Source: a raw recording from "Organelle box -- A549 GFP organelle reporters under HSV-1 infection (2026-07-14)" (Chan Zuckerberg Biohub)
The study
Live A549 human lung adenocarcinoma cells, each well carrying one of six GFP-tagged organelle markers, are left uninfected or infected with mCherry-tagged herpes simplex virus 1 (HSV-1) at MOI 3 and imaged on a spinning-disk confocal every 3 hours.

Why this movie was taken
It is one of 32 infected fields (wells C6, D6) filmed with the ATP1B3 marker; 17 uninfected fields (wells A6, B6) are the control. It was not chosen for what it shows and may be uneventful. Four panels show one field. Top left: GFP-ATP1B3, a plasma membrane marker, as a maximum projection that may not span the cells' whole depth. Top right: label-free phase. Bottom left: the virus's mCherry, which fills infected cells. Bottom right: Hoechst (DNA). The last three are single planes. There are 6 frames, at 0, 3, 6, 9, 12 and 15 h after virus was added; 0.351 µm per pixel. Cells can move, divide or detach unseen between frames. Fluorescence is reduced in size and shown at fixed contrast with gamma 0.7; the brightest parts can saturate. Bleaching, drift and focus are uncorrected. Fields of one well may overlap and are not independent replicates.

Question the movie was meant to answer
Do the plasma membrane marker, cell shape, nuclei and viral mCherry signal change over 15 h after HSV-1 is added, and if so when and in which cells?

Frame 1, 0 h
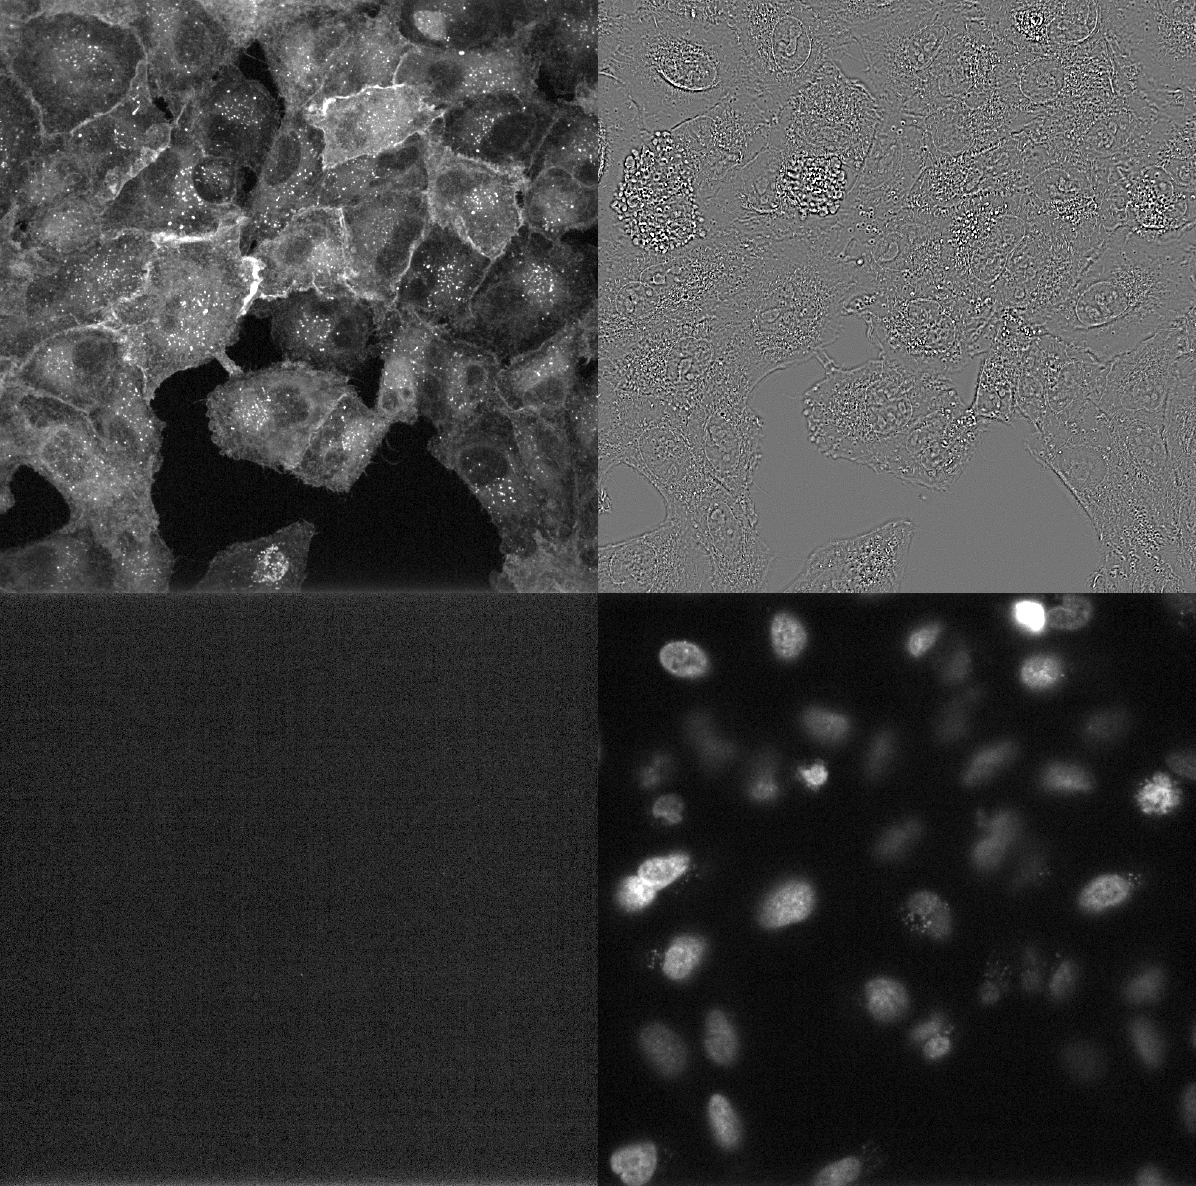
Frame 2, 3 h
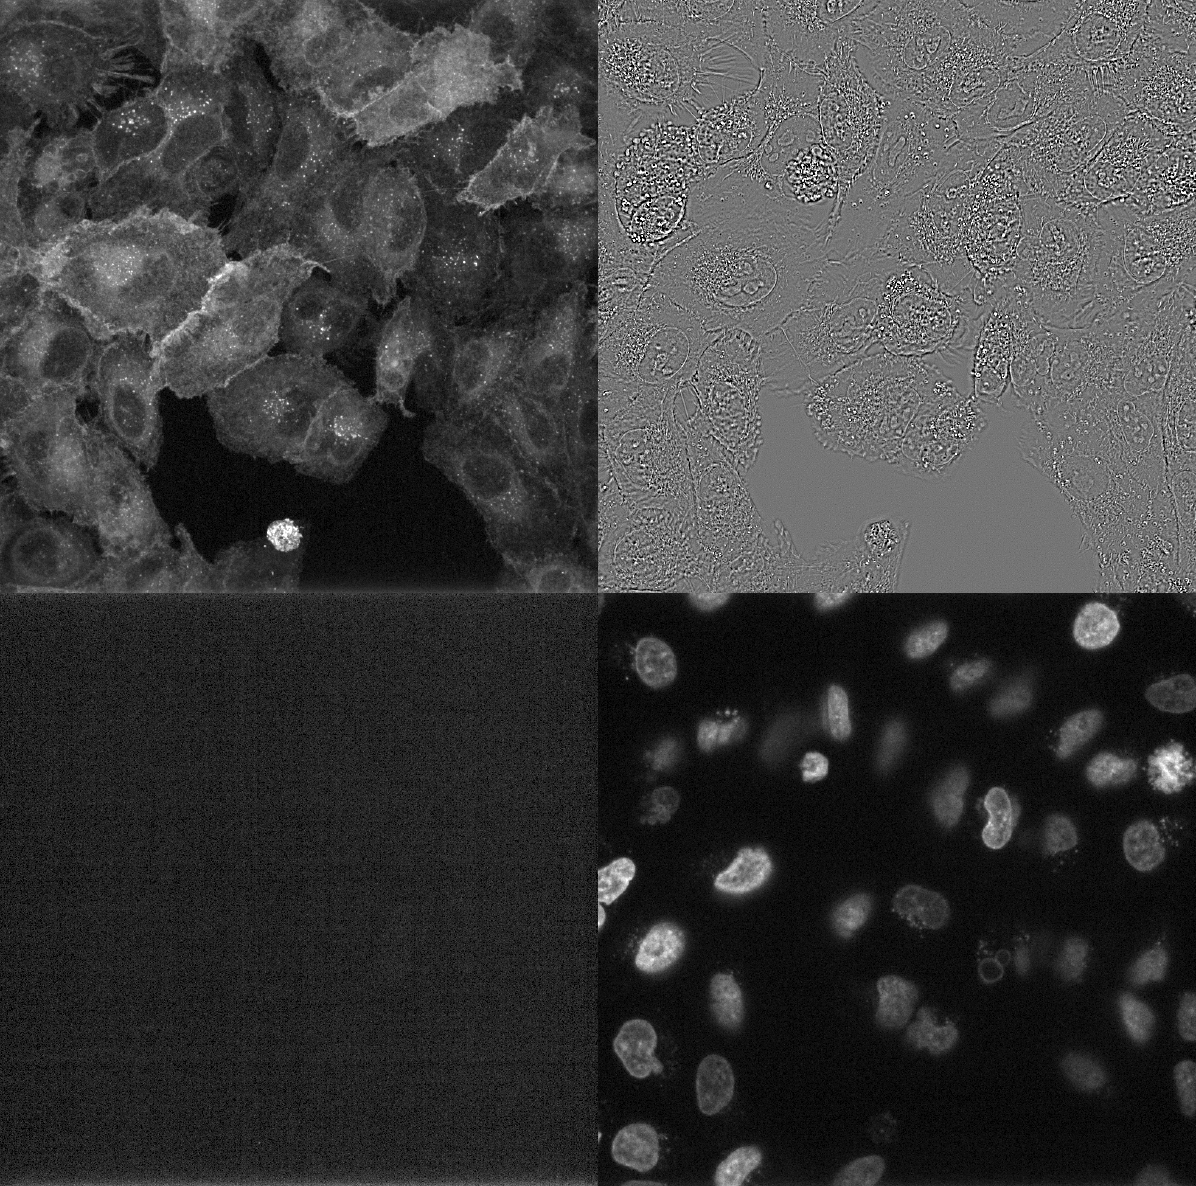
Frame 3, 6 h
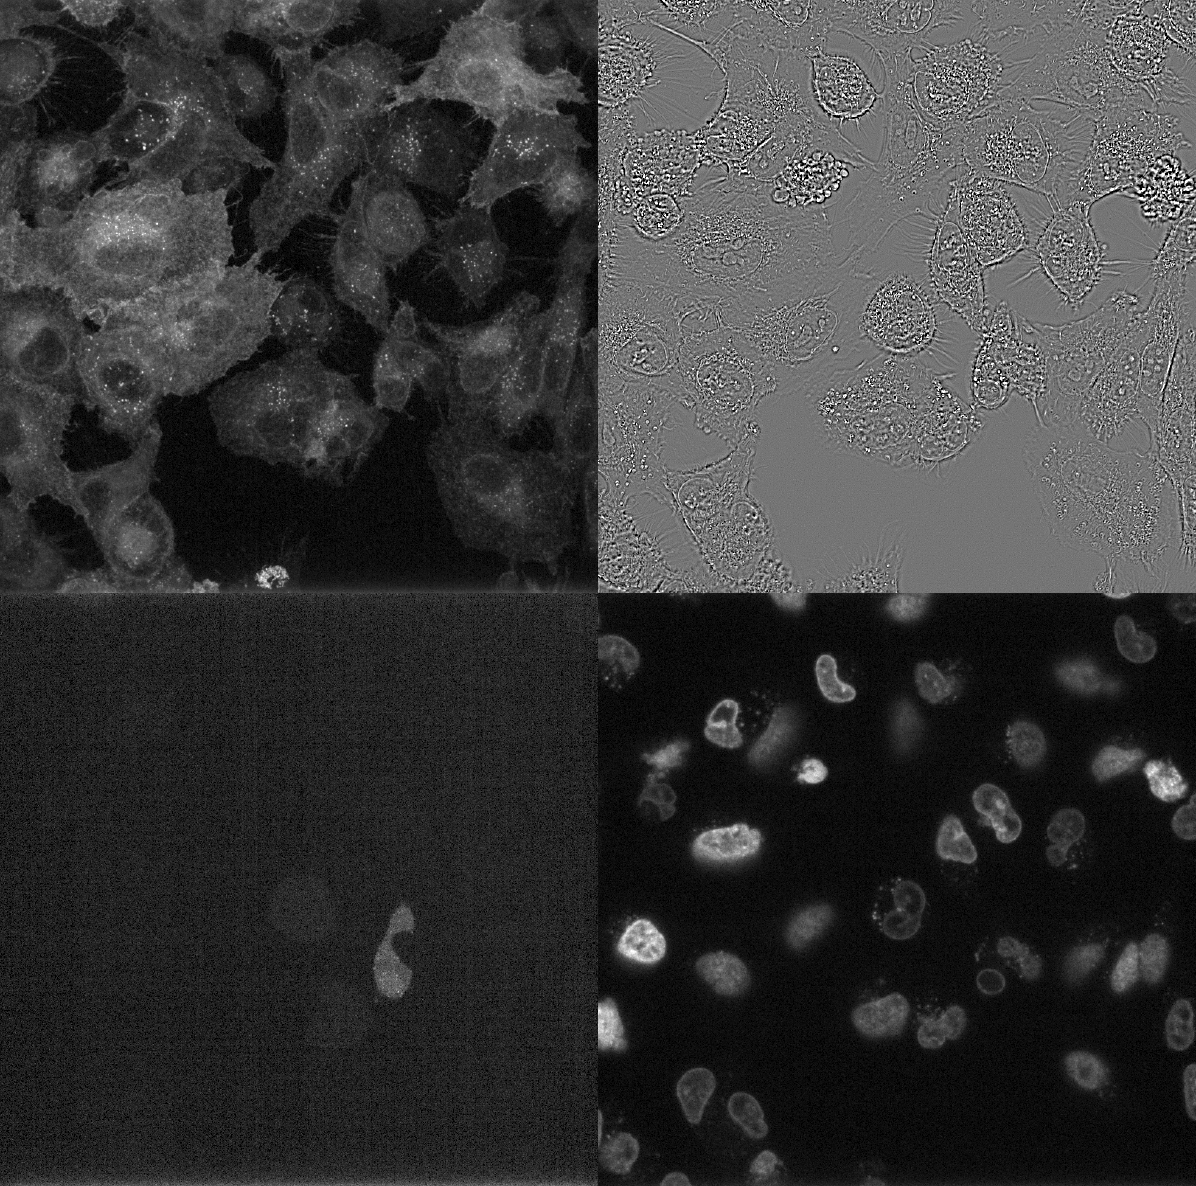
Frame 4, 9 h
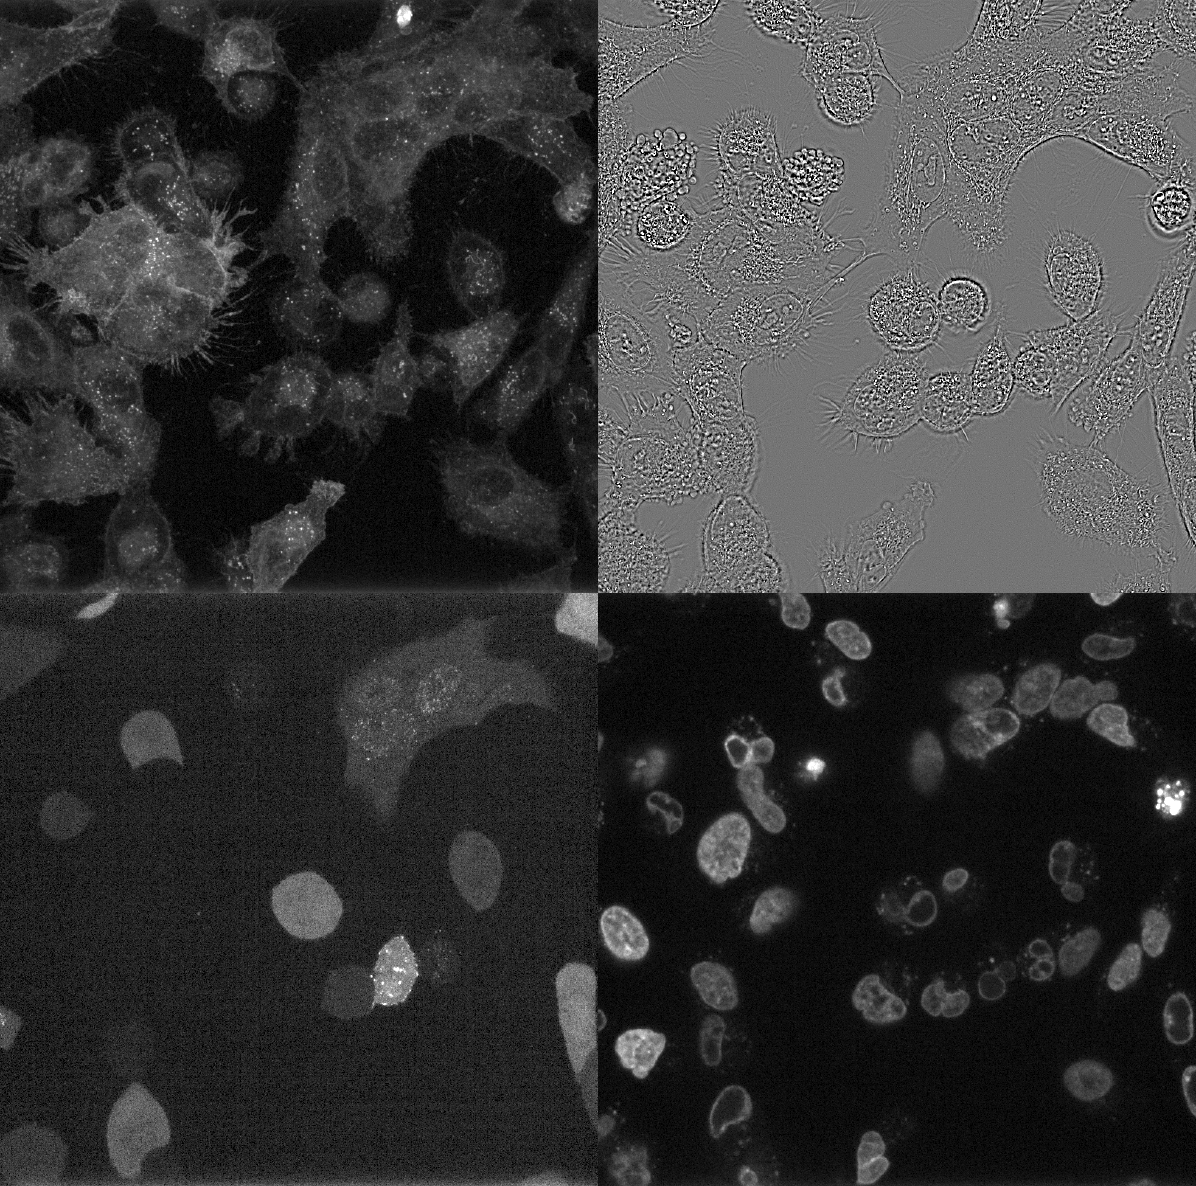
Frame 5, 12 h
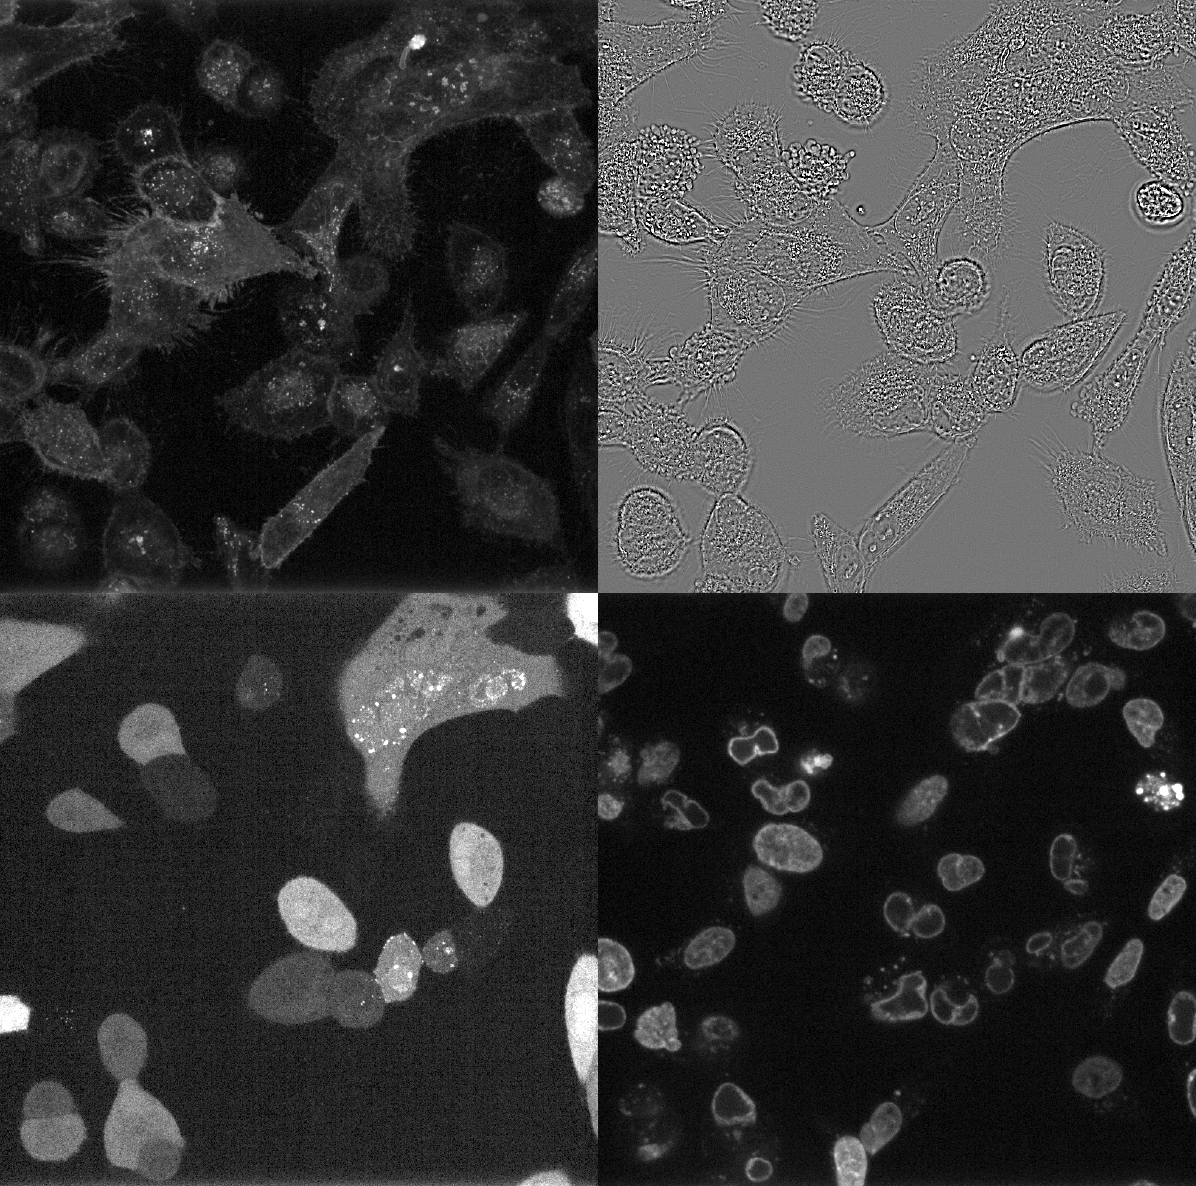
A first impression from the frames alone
A probable syncytium forms while viral reporter expression is still weak. Seen: nuclei here are separate and the region is mCherry-negative at 6 h. At 9 h weak mCherry is even across one broad spread body containing about four clustered nuclei. Known: HSV-1 glycoproteins can fuse cells. Inference: fusion occurred before or soon after visible expression in this group, so one expressing cell may have been diluted into negative neighbours, or input virions may have promoted fusion (fusion from without). Faint ATP1B3 lines between some nuclei leave closely packed, synchronously expressing cells possible.

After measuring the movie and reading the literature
Cells appear to merge early in herpes infection
In one place in this film, several lung cells that were separate and showed no clear viral red signal 6 hours after herpes virus was added appear, by 9 hours, as one large body with clustered nuclei and a shared, still weak red signal.

What decides fusion could not be tested: there is no dye transfer, no 3D membrane stain, no fusion block and nothing between 6 and 9 h. The claim is therefore about one body in this field, with one less certain repeat among three other infected fields.

At 6 h the upper part of the field holds separate cells with different ATP1B3, about 208 in the bright upper cell and 32 in the dim middle one, with a gap between them. mCherry is undetectable in three presumed contributors and marginal in a fourth. An earlier version of this report placed two measuring points beside that fourth cell; it is not dim, and the 17-fold range is withdrawn.

At 9 h one body of about 2470 um2 carries weak mCherry around five nuclear territories that agree closely (CV 0.079), and its cytoplasm is as even as that of single cells. The stronger evidence is ATP1B3: its CV inside the body is 0.204, against 0.596 in the same outline at 6 h, and only about 1 of 6942 overlapping windows of that shape across six movies is as even. The windows overlap and may include small gaps, so this is a ranking, not a p value. Signal falls sharply only at the body's border, and the body persists at 12 h.

Against this, even mCherry is not special by itself: neighbouring positive nuclei elsewhere agree within 15% in 8 of 14 pairs at 9 h, though some pairs are one cell. Packed, similarly expressing cells remain a rival.

The timing given by the first reader stands: the change fell between 6 and 9 h, while the reporter was absent or weak. Its mechanisms are weaker. Fusion from without normally appears by 3 h with special strains, yet these cells are distinct at 6 h. Dilution of one expressing cell is not shown; the body's summed signal exceeds every other object measured. Newly made viral glycoproteins are the simplest cause, but this is inference.

In field_D_6_14 a weak body appears at 9 h too, but part of it is a separate cell at 12 h; only a three-nucleus part is kept, in which one nucleus is full of puncta and the others are not. Two uninfected fields show no such body.

HSV-1 syncytia are well known. The nearest opened paper reports replication-independent fusion by gK mutants. The record has no paper and does not mention fusion or strain. What is left as new is the timing of a single event relative to a reporter in A549: modest, and mainly a warning that mCherry level may not report infection cell by cell.

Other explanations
1) Packed, similarly expressing unfused cells, about 0.13. For: neighbouring positive nuclei often match elsewhere; no 3D membranes. Against: ATP1B3 evenness and no internal step; 5 territories agree (CV 0.079). 
2) Pre-existing multinucleate cell or failed division, about 0.05. Seen in a control, but this region had separate cells at 6 h. A cell could also have moved in unseen. 
3) Fusion from without, about 0.07 (part of the 0.8). Published cases appear by 30-45 min to 3 h with a special strain and MOI 50; here cells are distinct at 6 h. Strain unknown. 
4) Dilution of one expressing cell into negative neighbours: possible, not shown. Summed single-plane excess of the body (2007) is above every other object measured (92-1124), which speaks against spreading of one ordinary cell's signal; cell depth prevents a firm test. 
5) Image processing: the GFP maximum projection can hide boundaries between stacked cells and smoothing lowers CV, but the null windows had the same processing. The body mask follows a cell border while null windows may include small gaps (over 95% covered), which favours my reading somewhat. mCherry and Hoechst are single planes, so projection cannot make the mCherry body.

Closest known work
Nearest: PMC12499918 (opened, passages): HSV-1 gK mutants form syncytia in Vero cells, dose-dependently, even when genome replication is blocked. Same: fusion without late replication. Differs: defined mutants, plaque-level assay, Vero. Left as new: only the single-event timing relative to a reporter in A549.
PMC1779275 (opened, passages): strain ANG path, fusion from without by 30-45 min to 3 h with cycloheximide, MOI 50, CHO-nectin-2. Much earlier than here.
PMC5962101 (opened, passages): wild-type HSV-1 forms many syncytia by 12 h with salubrinal; Vero, fixed, drug-induced.
PMC10892784 (opened, passages): gB alleles behind syncytia and fusion from without.
PMC13556964 (opened, passages): review; infected cells fuse with adjacent uninfected cells, the general model that fits here.
PMC3432071 (abstract only): VP26 tagging can give nuclear aggregates; a lead only for the puncta, tag unknown here.

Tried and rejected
My hand-placed GFP points (17-fold to 1.8-fold) are withdrawn, as two were off-cell; replaced by the window test. The '0 of 70 four-object combinations' comparison is dropped, since it compared distant objects, some with more than one cell; neighbouring pairs are the fairer test and are less favourable. Touching-nuclei cluster size does not discriminate: 1311 um2 in main at 9 h, up to 1036 in a control and 968 at 6 h in field_D_6_14. First nuclear-ring segmentation merged the cluster. Summed mCherry cannot settle dilution. Pixel CV of 0.65 in the field_D_6_14 body reflects puncta and mask. Drift (GFP 0 px, Hoechst 5 px), saturation and fixed-pattern noise do not explain the body. A link between puncta and fused bodies was not counted over all cells.

